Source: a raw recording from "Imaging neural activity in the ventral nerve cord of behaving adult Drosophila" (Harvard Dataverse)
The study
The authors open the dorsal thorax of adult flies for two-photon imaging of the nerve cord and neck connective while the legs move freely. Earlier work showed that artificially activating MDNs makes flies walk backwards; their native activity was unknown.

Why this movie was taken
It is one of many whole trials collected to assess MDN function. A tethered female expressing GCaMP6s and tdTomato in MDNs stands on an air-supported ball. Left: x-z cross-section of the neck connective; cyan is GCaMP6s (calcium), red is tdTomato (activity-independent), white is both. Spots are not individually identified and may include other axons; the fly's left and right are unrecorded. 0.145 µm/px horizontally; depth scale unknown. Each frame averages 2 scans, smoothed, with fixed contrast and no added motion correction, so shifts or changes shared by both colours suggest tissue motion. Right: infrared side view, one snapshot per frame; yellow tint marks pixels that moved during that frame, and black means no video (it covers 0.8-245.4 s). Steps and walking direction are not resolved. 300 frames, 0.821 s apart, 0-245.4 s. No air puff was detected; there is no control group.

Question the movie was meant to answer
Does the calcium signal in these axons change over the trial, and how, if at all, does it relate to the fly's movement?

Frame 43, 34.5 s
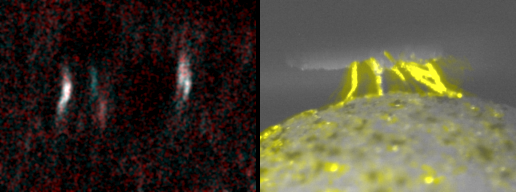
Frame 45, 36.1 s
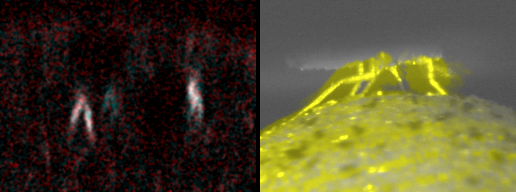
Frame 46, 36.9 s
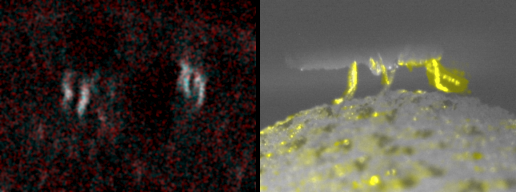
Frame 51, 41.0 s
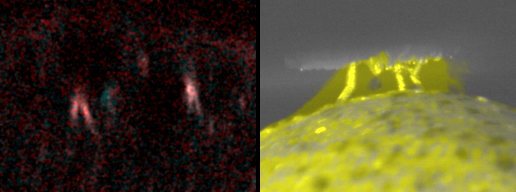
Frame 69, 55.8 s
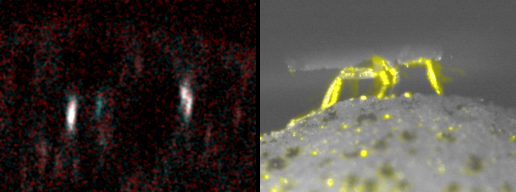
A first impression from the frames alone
Fast ball rotation mostly coincides with low MDN calcium, although the amount of ball moving does not predict it. Seen: ball speckles are drawn into streaks at 41.0, 41.9, 48.4, 119.0, 142.0, 238.0 and 245.4 s, and tdTomato dominates both axons in each. In GCaMP6s-rich frames with broad ball motion (16.4, 57.5, 93.6, 133.0, 235.6 s) the speckles stay compact, which suggests slower rotation during the exposure. Round speckles also occur with low calcium, so slow motion would permit high calcium without ensuring it. The notes compared calcium with moving area, which saturates and can hide speed. Exceptions: 20.5 s is smeared with fairly raised calcium, 36.1 s is intermediate, and 182.2 s is smooth during a modest rise. Inference: MDNs may be suppressed in fast, possibly forward, walking and available in slow or changing leg actions. The frames were a selected sample, so this is only a lead.

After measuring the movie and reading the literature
Fast ball rotation does not silence backward-walking neurons
In four trials from two flies, 30 of 143 frames with strongly smeared, fast-moving ball speckles still showed top-quartile calcium in the presumed backward-walking axons (36 to 37 expected by chance), so fast rotation does not exclude high calcium, although a slight tendency towards lower calcium cannot be dismissed.

The decisive test, signed ball velocity at full rate, could not be run here. What follows uses smear of ball speckles in one snapshot per frame as a stand-in for speed.

Moonwalker descending neurons make flies walk backwards, so silence during fast, presumably forward, walking would be natural. The first reader saw low calcium in frames where speckles were streaked. The named frames are mostly as described: after the tint was removed and smear calibrated, seven of seven streak frames tested are above median in smear and six of seven below median in calcium. The 'compact' examples are weaker: two of five, 71 and 115, are above median in smear on both measures.

The rule does not hold for the whole movie. Of 39 strongly smeared frames, 20 lie below median calcium and 9 in the top quartile, a chance-like share. Frames 4, 102, 104 and 162 show smeared speckles beside strongly cyan axons. Over four trials from two flies, 30 of 143 strongly smeared frames are top-quartile, against 36.5 expected (p 0.11).

Some results go the other way. With a looser cut, 38 of 206 frames are top-quartile against 52.6 expected (p 0.006), falling to p 0.13 after slow trends are removed, and 56% are below median (p 0.02-0.03). In fly 2, blur and calcium correlate at about -0.15 in both trials, and in the main movie this survives control for moving area (-0.12, p 0.022). Yet the fastest 53 frames show no depletion (13 against 13.7), unlike a speed gate, and fly 3 has no significant effect. Planted calcium-filtered halvings (1.0 log2) were found by anisotropy in 60-100% of tests, smaller ones less often. So a strong gate is disfavoured; a modest dip is open.

Frame selection is my inferred cause: calcium changes over many frames, smear is nearly independent between frames, and calcium was higher early in the main trial. Two-scan averaging and clipping could contribute to the small correlation, but cannot explain the cyan axons in fast frames.

The source paper already related MDN calcium rises to signed ball velocity and found brief backward walking. Larval MDNs are active in backward and not forward crawling, and an adult population study found weak speed coding. Seen: no exclusion of high calcium at high smear in these four trials. Untested: direction, true speed, mechanism, and other flies.

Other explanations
1. MDNs are strongly suppressed in fast walking (first reader): about 4%. For: 6 of 7 named frames; looser-cut depletion. Against: 30 of 143 fast frames are top-quartile, and no depletion in the fastest 53.

2. A real small dip during vigorous locomotion, from direction or behavioural state: about 35%, and compatible with the best explanation. For: 116 of 206 frames below median (p 0.02-0.03); in fly2_1425 moving area predicts lower calcium (rho -0.26, p 0.004; -0.33 at one-frame lag). Against: tests uncorrected; high-calcium depletion loses significance after detrending; no significant effect in fly 3 at any cut when taken alone.

3. Smear reflects focus, texture or exposure: partial contribution. For: blur and anisotropy agree only at rho 0.44-0.49 in fly 3. Against: stable still-frame values and opposite responses to horizontal and vertical blur.

4. Projection, averaging or display. Two-scan averaging splits moving axons, and bright pixels are clipped (over 10% of GCaMP mask pixels in 14-55 frames per axon). These could not create the cyan axons in fast frames, since both colours move together, but could contribute to a tiny correlation: tdTomato alone has rho with smear of -0.24 to +0.05. One snapshot per 0.8-1.0 s frame also weakens any true speed link. Showing about 50 of 300 frames could produce the reader's impression.

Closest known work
Nearest: PMC6197219 (passages opened): same dataset; MDN rises align with backward rotation. Differs: direction rather than absolute speed, and rises rather than lows. What is left as new here is only a weak, inconsistent smear-calcium tendency.

PMC6097840 (passages opened): in intact larvae, CaMPARI shows MDNs active in backward and not forward crawling. Same idea of quiet MDNs in forward locomotion, but larval and without a speed axis.

PMC9605690 (passages opened): adult descending-neuron populations on a ball encode speed only weakly; backward walking was too scarce and brief to analyse. MDNs are not identified among the recorded cells in the passages read.

PMC7710706 (passages opened): MDN activation drives backward walking and its leg-circuit targets are mapped; no native MDN recording in the passages read.

PMC11446846 (passages opened): optogenetic MDN co-activation with halting neurons; no native MDN calcium in the passages read.

PMC8298091 (abstract opening only, in search results): compares the larval MDN circuit, including Pair1 inhibition of forward crawling, with the adult.

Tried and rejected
Lags of +/-8 frames: in fly3_1617 anisotropy gives rho -0.26 at lag -4 and +0.17 at +4, and moving area -0.26 and +0.29; this sign-changing pattern was not tested for significance. Smoothing over 3 and 7 frames: main blur -0.21 (p 0.004-0.015), anisotropy not significant; fly2_1425 anisotropy -0.24 to -0.28 (p 0.015-0.019), blur -0.19 to -0.24 (p 0.033-0.041); fly 3 not significant. Moving frames only: main blur -0.11 (p 0.015), fly2_1425 -0.13 to -0.15 (p 0.02-0.03), fly 3 not significant. Raw correlations in fly 2 are significant before detrending (rho -0.11 to -0.21, p 0.004-0.026). Tint-map anisotropy, tried as a whole-interval travel measure, failed its control (rho with smear -0.02 to 0.10), so its null is not used. An earlier power test without calcium filtering (83-100% for a 0.5 log2 drop) was too optimistic and is replaced by a check. P values are uncorrected; the single-movie floor is near 0.004.

